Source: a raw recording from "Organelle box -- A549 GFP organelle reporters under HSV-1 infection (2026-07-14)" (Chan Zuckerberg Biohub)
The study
Live A549 human lung adenocarcinoma cells, each well carrying one GFP organelle marker (NCLN, EDC4, ATG101, MAP1LC3B, PNPLA2 or ATP1B3), are left uninfected or given mCherry-tagged herpes simplex virus 1 (HSV-1) at MOI 3, and imaged every 3 h on a spinning-disk confocal.

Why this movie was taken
It is one of 32 infected fields (wells C1, D1) filmed with the NCLN marker; 16 uninfected fields (A1, B1) are controls. It was not chosen for what it shows and may be uneventful. Top left: GFP-NCLN, endoplasmic reticulum marker (maximum projection, perhaps not the cells' whole depth). Top right: label-free phase, one plane. Bottom left: viral mCherry, which fills infected cells, one plane. Bottom right: Hoechst (DNA), one plane. Six frames: 0, 3, 6, 9, 12 and 15 h after virus addition; 0.351 µm per pixel. Fluorescence is reduced in size, at gamma 0.7 and fixed contrast; the brightest parts can saturate. Bleaching, drift and focus are uncorrected. Cells can move, divide or detach unseen between frames. Fields of one well may overlap and are not independent replicates.

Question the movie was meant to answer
Do the ER marker, cell shape, nuclear DNA stain and viral mCherry signal change over 15 h after virus addition, and if so when and in which cells?

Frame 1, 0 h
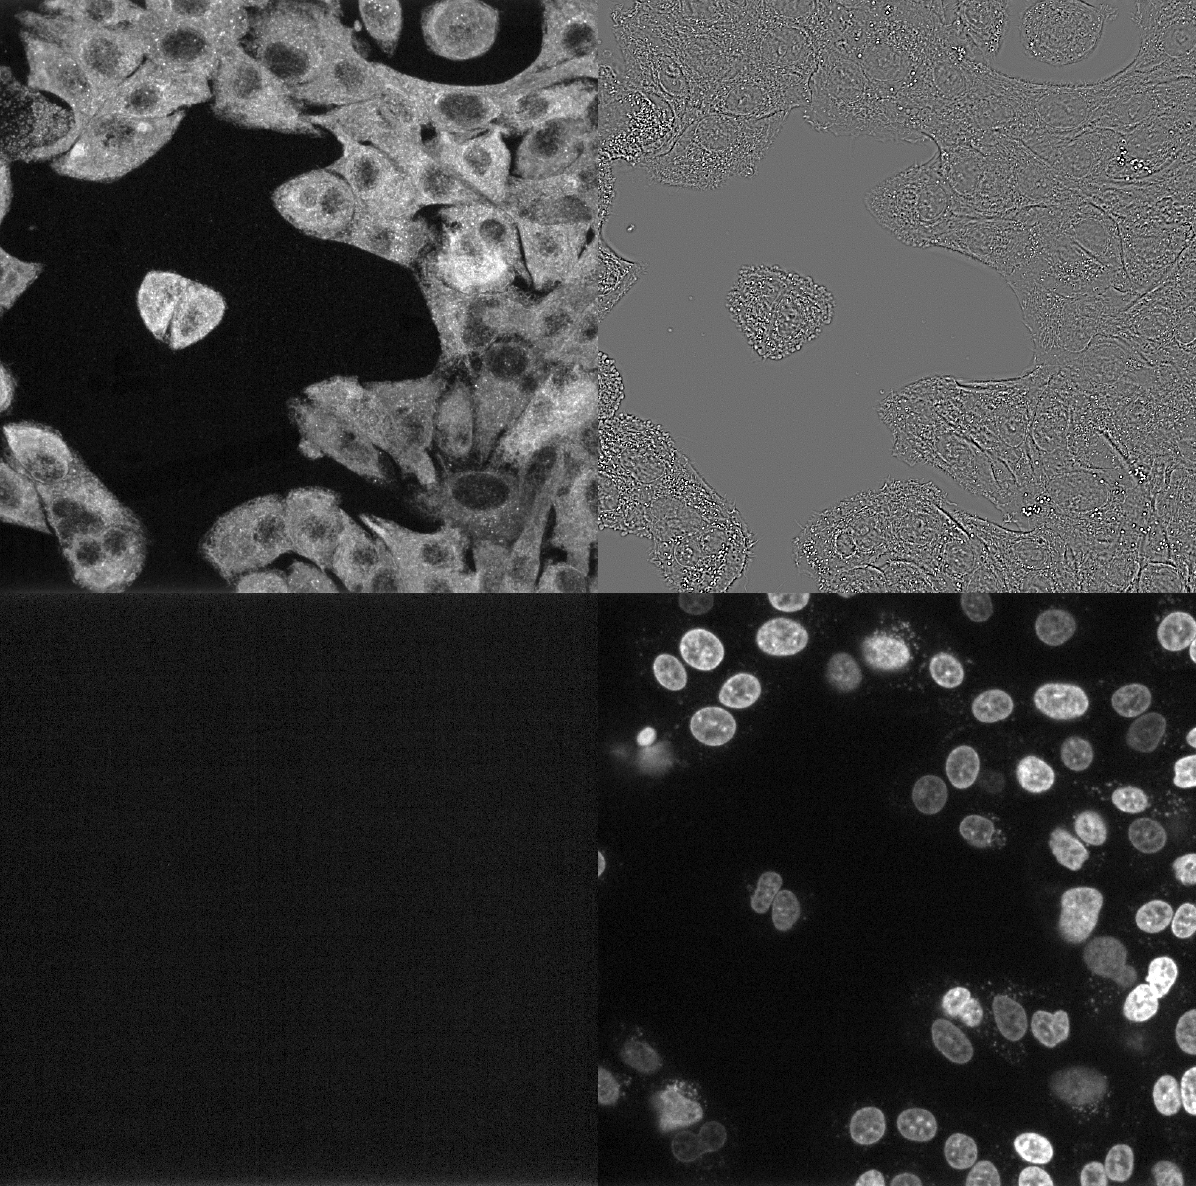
These are A549 lung epithelial cells, growing as spread islands around bare substrate, with one closely attached pair in the gap. GFP-NCLN reports nicalin, an ER membrane protein that works with partners at the translocon, where multipass membrane proteins are inserted. The ER is continuous with the nuclear envelope, so the marker fills the cytoplasm, leaves most nuclei dark and traces a rim around the large nucleus of a flat cell in the lower island. Its level differs between cells before any visible infection.

From other work, HSV-1 fuses with the cell, its capsids travel along microtubules to nuclear pores, and viral DNA is transcribed and copied in the nucleus, pushing host chromatin aside. Viral glycoproteins are made in the ER, and capsids leave through the nuclear envelope, so the virus draws on both compartments being filmed. At MOI 3, most cells should receive virus if the titre holds for A549.

No cell yet shows mCherry above background, as expected before viral gene expression. Most nuclei are smooth ovals with textured chromatin, though some are lobed, and the cells are flat and attached. One granular, GFP-poor cell at the left edge lies by a small, condensed nucleus; it is probably dying, too early to blame on the virus.

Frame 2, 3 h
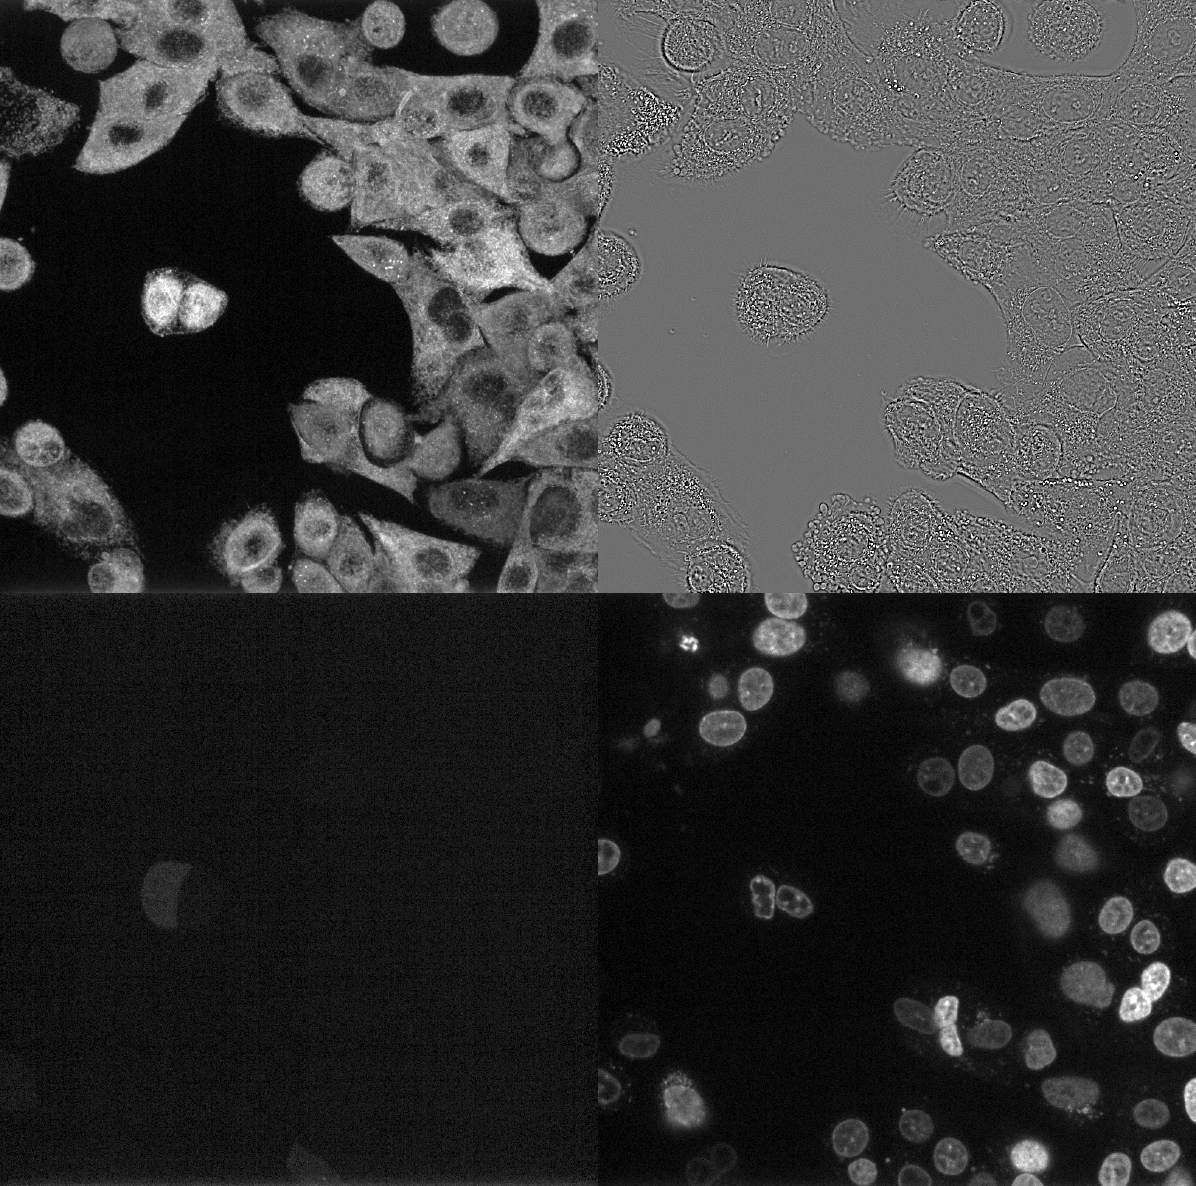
Infection has begun to show in a few cells. The left cell of the isolated pair now makes faint viral mCherry, ending sharply at its neighbour, and another weakly positive cell lies at the bottom edge. Traces also appear in the pair's right cell, in a cell at the lower left edge and in a rounding cell at the gap's upper edge. Three hours is not unusually early: in Vero cells given an mCherry virus at MOI 5, most cells switched on between about 1.7 and 5 h (PMC5671993). The promoter here is unknown.

The pair's textured nuclei are turning into bright rims around darker interiors, further in the left cell, while the right still holds coarse clumps. That fits chromatin being pushed aside by early viral replication compartments; nuclear change may precede detectable reporter, since one nucleus at the top edge is also hollowing without clear mCherry.

The pair has contracted by about 15%. Its GFP-NCLN is only slightly brighter per area and no greater in total, so ER is probably packed into thicker cells rather than newly made. Several cells without clear mCherry have also rounded. Uninfected fields kept spreading over these hours, so early infection is a likelier cause than culture stress. One rounded cell, at upper left, holds compact, clumped DNA, either mitotic or dying. Most cells remain spread with textured nuclei.

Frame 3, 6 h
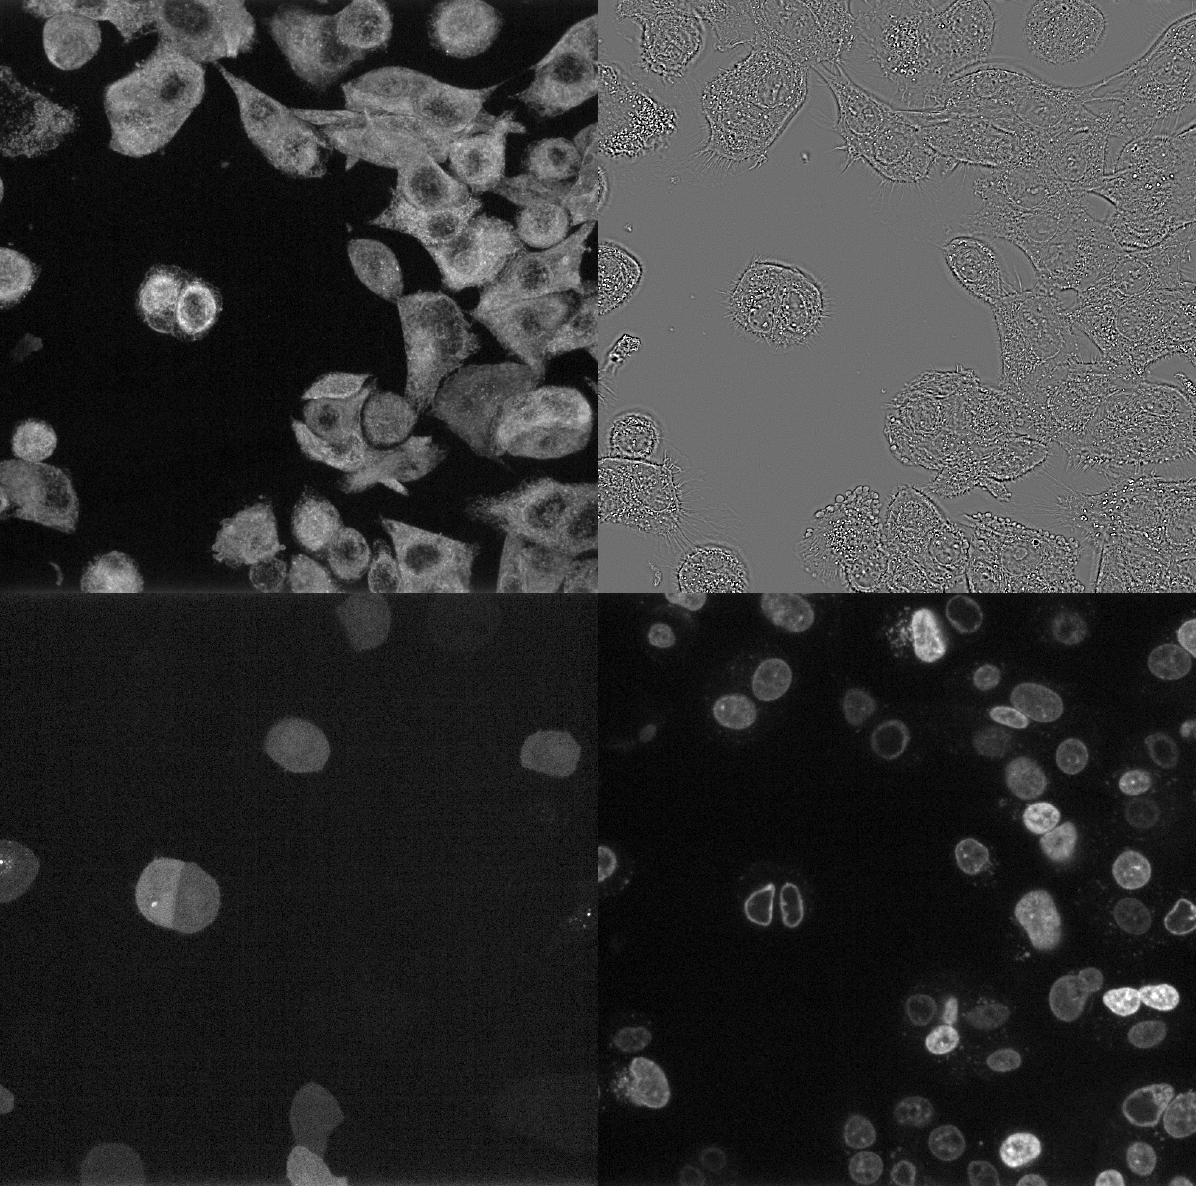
Viral gene expression has spread from a handful of weak cells to about twelve, so infection is advancing asynchronously. Both cells of the isolated pair now make clear mCherry, the left more strongly, and both nuclei are fully hollow. The right cell's nucleus had begun to hollow while mCherry was barely detectable, supporting nuclear change as the earlier visible step. Newly positive cells at the top and upper edge of the gap also have dark-centred nuclei with Hoechst-bright rims. In the cluster below the gap, one nucleus is hollow while its cell shows no clear mCherry. A hollow nucleus at the right edge has little diffuse mCherry but bright puncta lying over it. Replication compartments are probably filling these nuclei and pressing host chromatin against the envelope.

In the pair's right cell, GFP-NCLN now forms a bright ring around the nucleus, as if ER has gathered there. The pair's overall GFP has dropped from its 3 h level by about a third, by redistribution, loss or bleaching.

Gaps have opened as island cells contract, leaving spiky edges that are probably retraction fibres. Cells covered about 61% of the field at 0 h and now cover about half, whereas cover rose in three uninfected fields over the same hours. Culture stress alone is therefore an unlikely cause. Many contracted cells remain mCherry-negative, so early infection or signals from infected neighbours could contribute. The upper-left cell that held clumped DNA now has a round, textured nucleus, so it had probably been dividing rather than dying.

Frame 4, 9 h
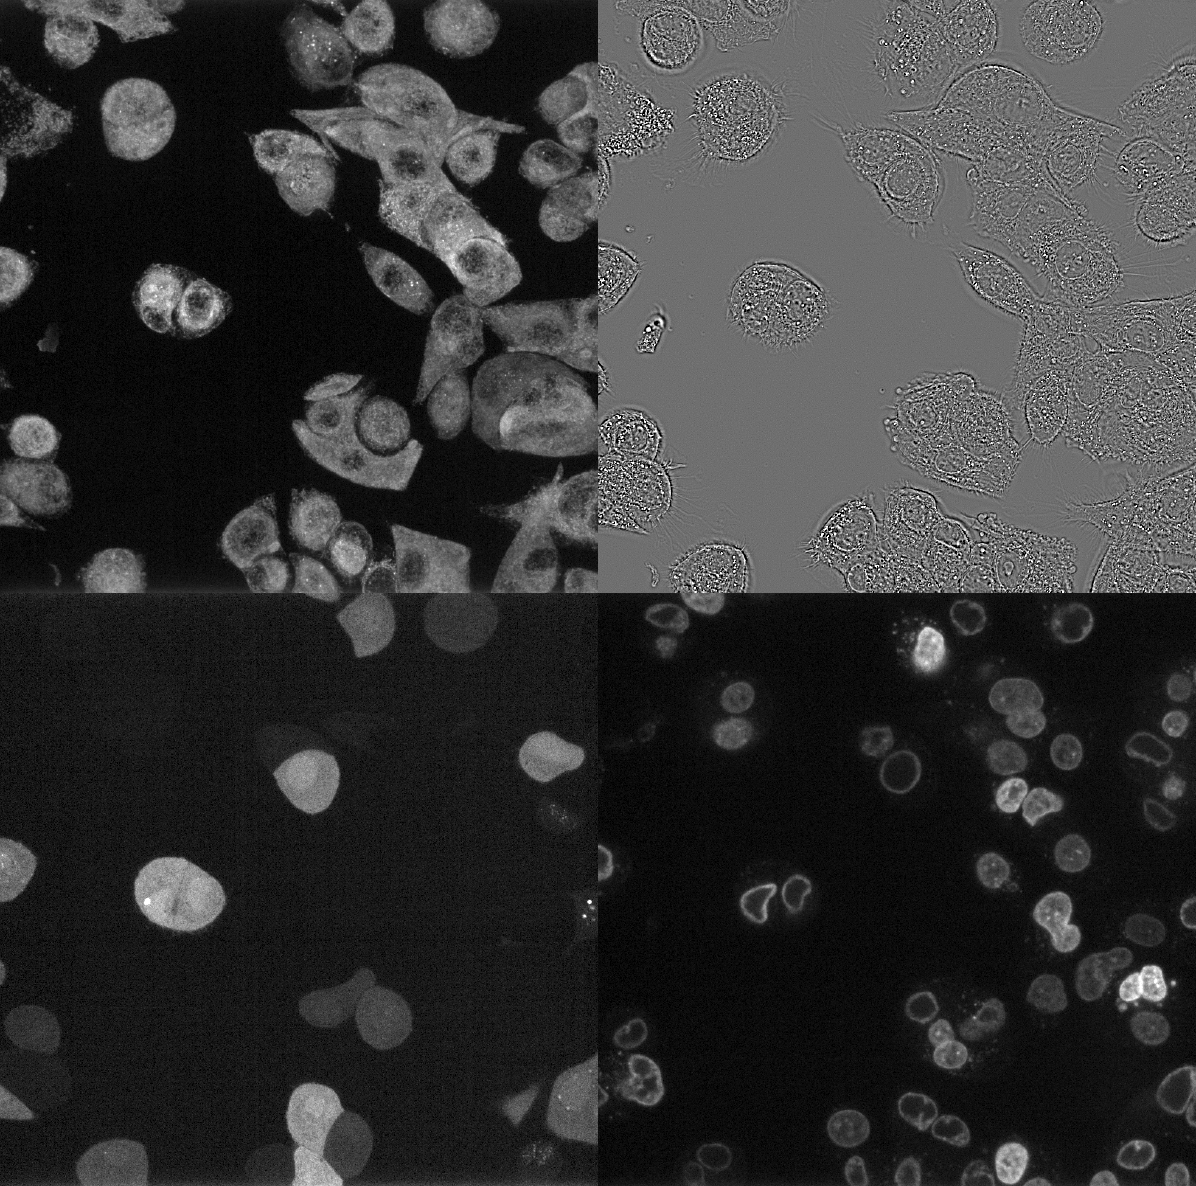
Infection has moved from onset into strong viral expression. Cells already positive at 6 h have brightened sharply, and newly positive cells, including several in the lower islands, bring the count to somewhat over twenty. The pair's right cell has nearly caught up with its partner, so the two differed mainly in timing.

Nuclear remodelling is spreading too. The top cell, barely mCherry-positive at 6 h with a largely textured nucleus, now has a hollow one, and a neighbour of the ring-nucleus cell is weakly positive before hollowing, so nuclear change does not always precede visible reporter. The opposite order also occurs: the cluster cell that was hollow but not clearly positive at 6 h now makes mCherry. The ring nucleus at the gap's upper edge has widened from about 14 to 16 µm, probably as replication compartments expand, though flattening could add. The pair's hollow nuclei have become indented, perhaps pressed by crowded cytoplasm or weakened by lamina disruption, which HSV-1 causes in other work.

GFP-NCLN in the pair is patchier, with dark patches over the nuclei, whereas most other positive cells show no consistent ER change. The right island has broken into clusters, and the upper-left cells have rounded with at most a trace of mCherry. One of these has a hollow nucleus already, so rounding before the reporter can still reflect infection.

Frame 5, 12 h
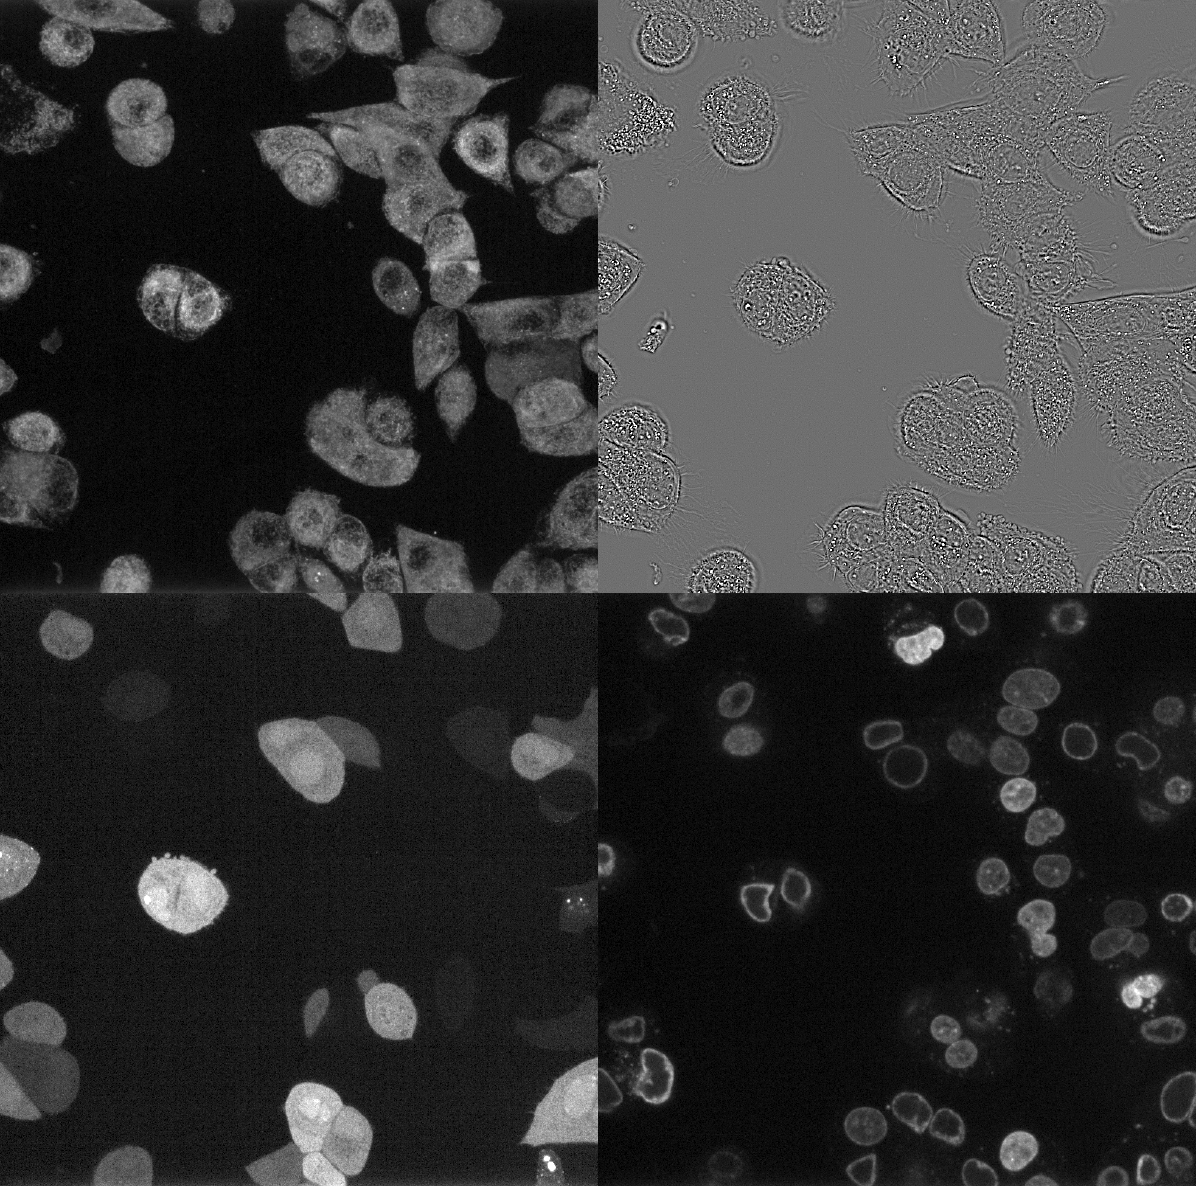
Viral expression keeps rising in the first cells while infection still recruits new ones. The isolated pair, brightest in mCherry, now bulges small mCherry-filled blebs along one edge, suggesting that the membrane is detaching from a contractile cortex. Blebs are not specific to late infection here: the pair's edge was beaded at 0 h, and an mCherry-negative cell in the bottom island blebbed at 3–6 h. The pair's nuclei remain hollow rather than fragmenting, which argues against classical apoptosis so far. In the left cell, the coarse GFP-NCLN mesh with dark holes lies over the hollow nucleus, so the darkness is mainly the nucleus seen through a thin, uneven layer of ER; cytoplasmic vacuoles need not be involved.

Roughly thirty cells are now mCherry-positive, several only faintly. At the gap's upper edge, the ring-nucleus cell's neighbour has gone from weak to strong mCherry as its nucleus hollowed. To the right, another cell has hollowed its nucleus and become weakly positive within the same 3 h. The upper-left rounded cell that was already hollow at 9 h is now strongly positive, a clear case of nucleus first. The two steps fall close together, in variable order.

In the doublet below it, one rounded cell is weakly positive; its earlier rounding may have been early infection after all. The crescent-shaped cell keeps two textured nuclei without clear mCherry, and it now overlies the positive cluster cell beside it.

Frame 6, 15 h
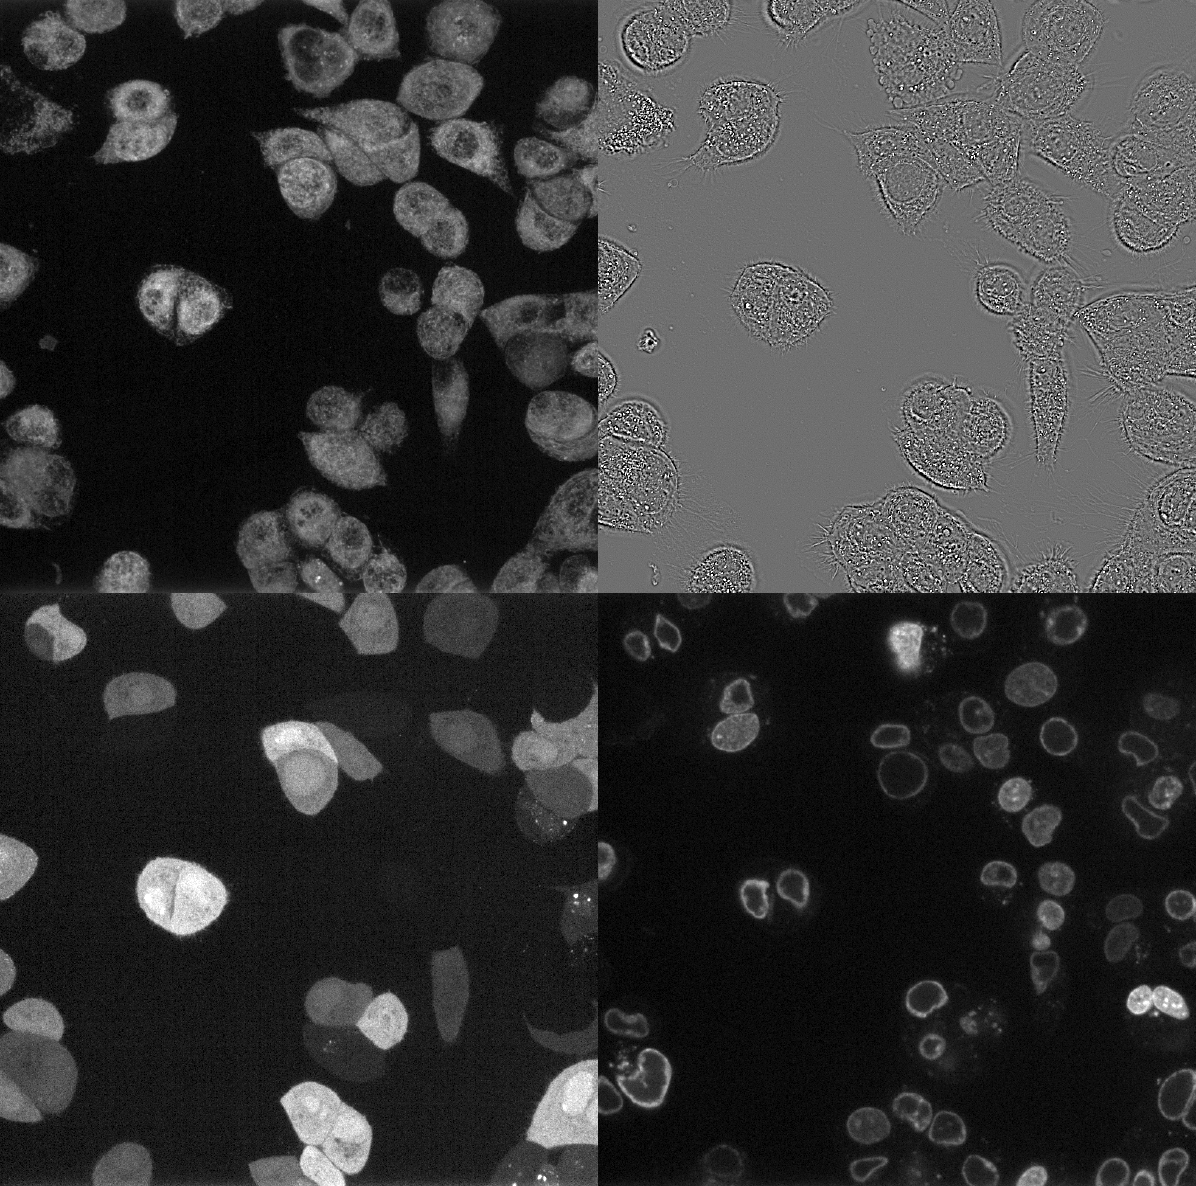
Infection is now reaching late cells, while the earliest ones stay attached. The crescent-shaped cell has drawn back from its cluster, becoming weakly mCherry-positive, and its one nucleus in view is small and rimmed. The rounded cell thus exposed above it is not new: it is probably the cluster cell that was hollow at 6 h and positive at 9 h. In the upper-left doublet, the weakly positive cell has brightened and hollowed its nucleus while its attached partner, barely above background, keeps a textured one, so close contact does not guarantee synchronous infection. A cell to the right of the gap-edge group, weakly positive and already hollow at 12 h, now expresses strong mCherry. Nearly forty cells are positive. Some latecomers may be second-round infections, since other work detects HSV-1 progeny from about 6 h (PMC5671993); nothing here separates these from slow first-round ones.

The isolated pair has lost its blebs without lysing, so the blebbing was reversible and probably reflected cortical tension. GFP-NCLN now lies more evenly over its right nucleus, while the left nucleus still shows dark beneath a mesh.

GFP-NCLN still shows no uniform infection response. Beside the gap, one cell has rounded, with ER crowded to one side and only a trace of mCherry, and several neighbours keep textured nuclei. These may be uninfected or simply later.

